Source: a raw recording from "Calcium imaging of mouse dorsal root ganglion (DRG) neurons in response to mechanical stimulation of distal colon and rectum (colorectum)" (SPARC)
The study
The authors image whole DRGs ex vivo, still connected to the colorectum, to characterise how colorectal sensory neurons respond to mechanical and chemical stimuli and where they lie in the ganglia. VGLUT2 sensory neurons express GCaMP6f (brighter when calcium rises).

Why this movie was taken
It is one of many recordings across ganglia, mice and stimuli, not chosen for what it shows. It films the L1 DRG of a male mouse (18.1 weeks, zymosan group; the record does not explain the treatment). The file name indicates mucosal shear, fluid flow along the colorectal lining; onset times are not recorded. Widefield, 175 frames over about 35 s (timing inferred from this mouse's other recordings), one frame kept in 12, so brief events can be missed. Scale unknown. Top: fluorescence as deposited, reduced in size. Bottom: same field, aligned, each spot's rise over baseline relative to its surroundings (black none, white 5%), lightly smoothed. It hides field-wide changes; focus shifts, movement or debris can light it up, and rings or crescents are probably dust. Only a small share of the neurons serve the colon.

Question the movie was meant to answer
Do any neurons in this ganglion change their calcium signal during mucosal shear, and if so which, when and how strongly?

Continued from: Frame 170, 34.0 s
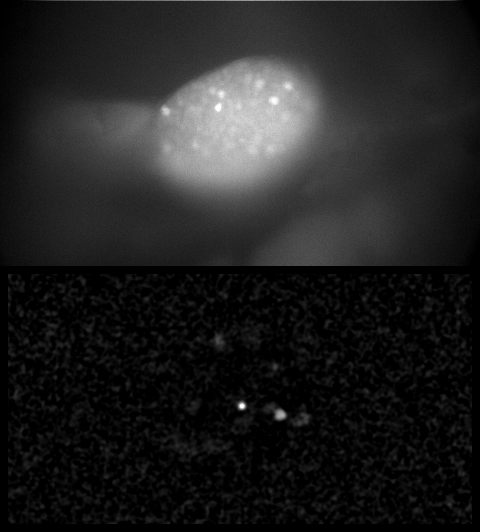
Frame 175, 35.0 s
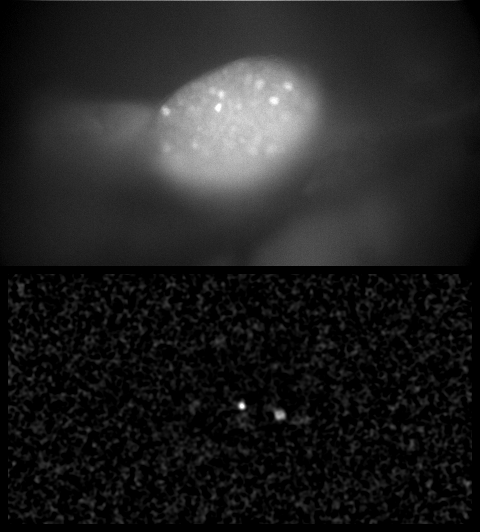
The middle neuron ends the recording with its calcium still at the 5% ceiling, about twenty-two seconds after emerging, so its recovery is never seen and ongoing spiking remains the likeliest supply. The initially weak neuron beside it holds near 3.5% and in place, in tissue that has lain almost still since about 27.4 s, which strengthens the case that its signal is calcium in a neuron rather than local movement. The ragged patch beyond it changes little, and only looks weaker at 35.0 s because noise rises across the whole field in that frame.

The upper-edge signal weakens gradually from 34.4 s, again without a soma's shape, as if the tissue were settling. The mark over the bright far upper soma also stays near 1% and is merely buried in that last noise, so no calcium clearance is shown.

A few neurons therefore changed their calcium at different times and for different durations. If the trembling from about 5.3 to 27.4 s marks the flow, none switched on promptly at its start or off at its end, so the movie gives no clear case of a soma tracking shear.

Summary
Sensory neuron somata in this L1 ganglion probably report their axons' firing: spikes open calcium channels, GCaMP6f brightens, and pumps and organelles then clear the calcium. Two somata have raised calcium at 0.0 s. The weaker falls to half by about 3 s and to baseline by about 8 s. The stronger holds a level plateau until about 9.4 s, then declines steadily to background by about 21 s. A middle soma and a far upper one emerge from about 13–14.7 s. The far upper cell peaks near 15.3 s and fades by about 17.3 s, with hints of weaker events near 13 and 18.5–19 s. The middle cell reaches the 5% ceiling by about 17.5 s and holds it to 35 s, probably through ongoing spikes. The initially weaker neuron rises again from about 23–24 s, at the same place, to about 3.5% at 35.0 s.

The whole ganglion trembles from about 5.3 to 27.4 s and is almost still before and after. This ganglion's other two shear recordings tremble over nearly the same window, so it probably marks the flow. Most other neurons, including the brightest, show no convincing change, and the edge patches fit tissue movement.

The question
The movie answers this partly. Probably four neurons change calcium: the first strong cell (at least 5%, 0 to about 11 s), the initially weaker cell (about 3.5% at the start and again late), the far upper cell (about 3.4% near 15.3 s) and the middle cell (at least 5% from about 17.5 s). The frames at 0.0, 9.3, 15.3 and 35.0 s show them best. No onset time is recorded. If the tremble marks flow, two cells were active before it; the middle and far upper cells rose about eight to nine seconds into it; and the middle and initially weaker cells stayed high for more than seven seconds after it. None starts or stops promptly with the flow. Delayed or lingering responses remain possible, but ongoing activity is at least as likely, and nothing shows that these cells serve the colon.

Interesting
1. One neuron probably activates twice, with about 15 s near baseline between. The same site also brightens repeatedly in another shear recording of this ganglion, including after the trembling stops, and during a distension recording. Intermittent spontaneous firing is therefore likelier than a response to shear. Confidence is moderate, because a neighbouring lobe and patch suggest some local movement. Full-rate recordings with no stimulus would test it.

2. The middle and far upper neurons emerge almost together, yet one holds a plateau beyond the probable end of flow and the other fades within three seconds. They could be slowly and rapidly adapting afferents sharing a delayed input, or two independent cells. The difference in duration is clear; the shared input is a guess. Repeated, timed shear with simultaneous nerve recording would test both.

3. The strong and middle neurons hold smooth plateaus without separate transients. In a similar preparation single spikes stay distinct up to about 4 Hz and fuse by 8 Hz, and GCaMP6f recovers within 1–2 s (PMC6513768). These cells may therefore fire faster than a few spikes per second, or draw on slow calcium release from stores. Five frames per second cannot settle this; the full-rate frames, and blocking axonal spikes, could.

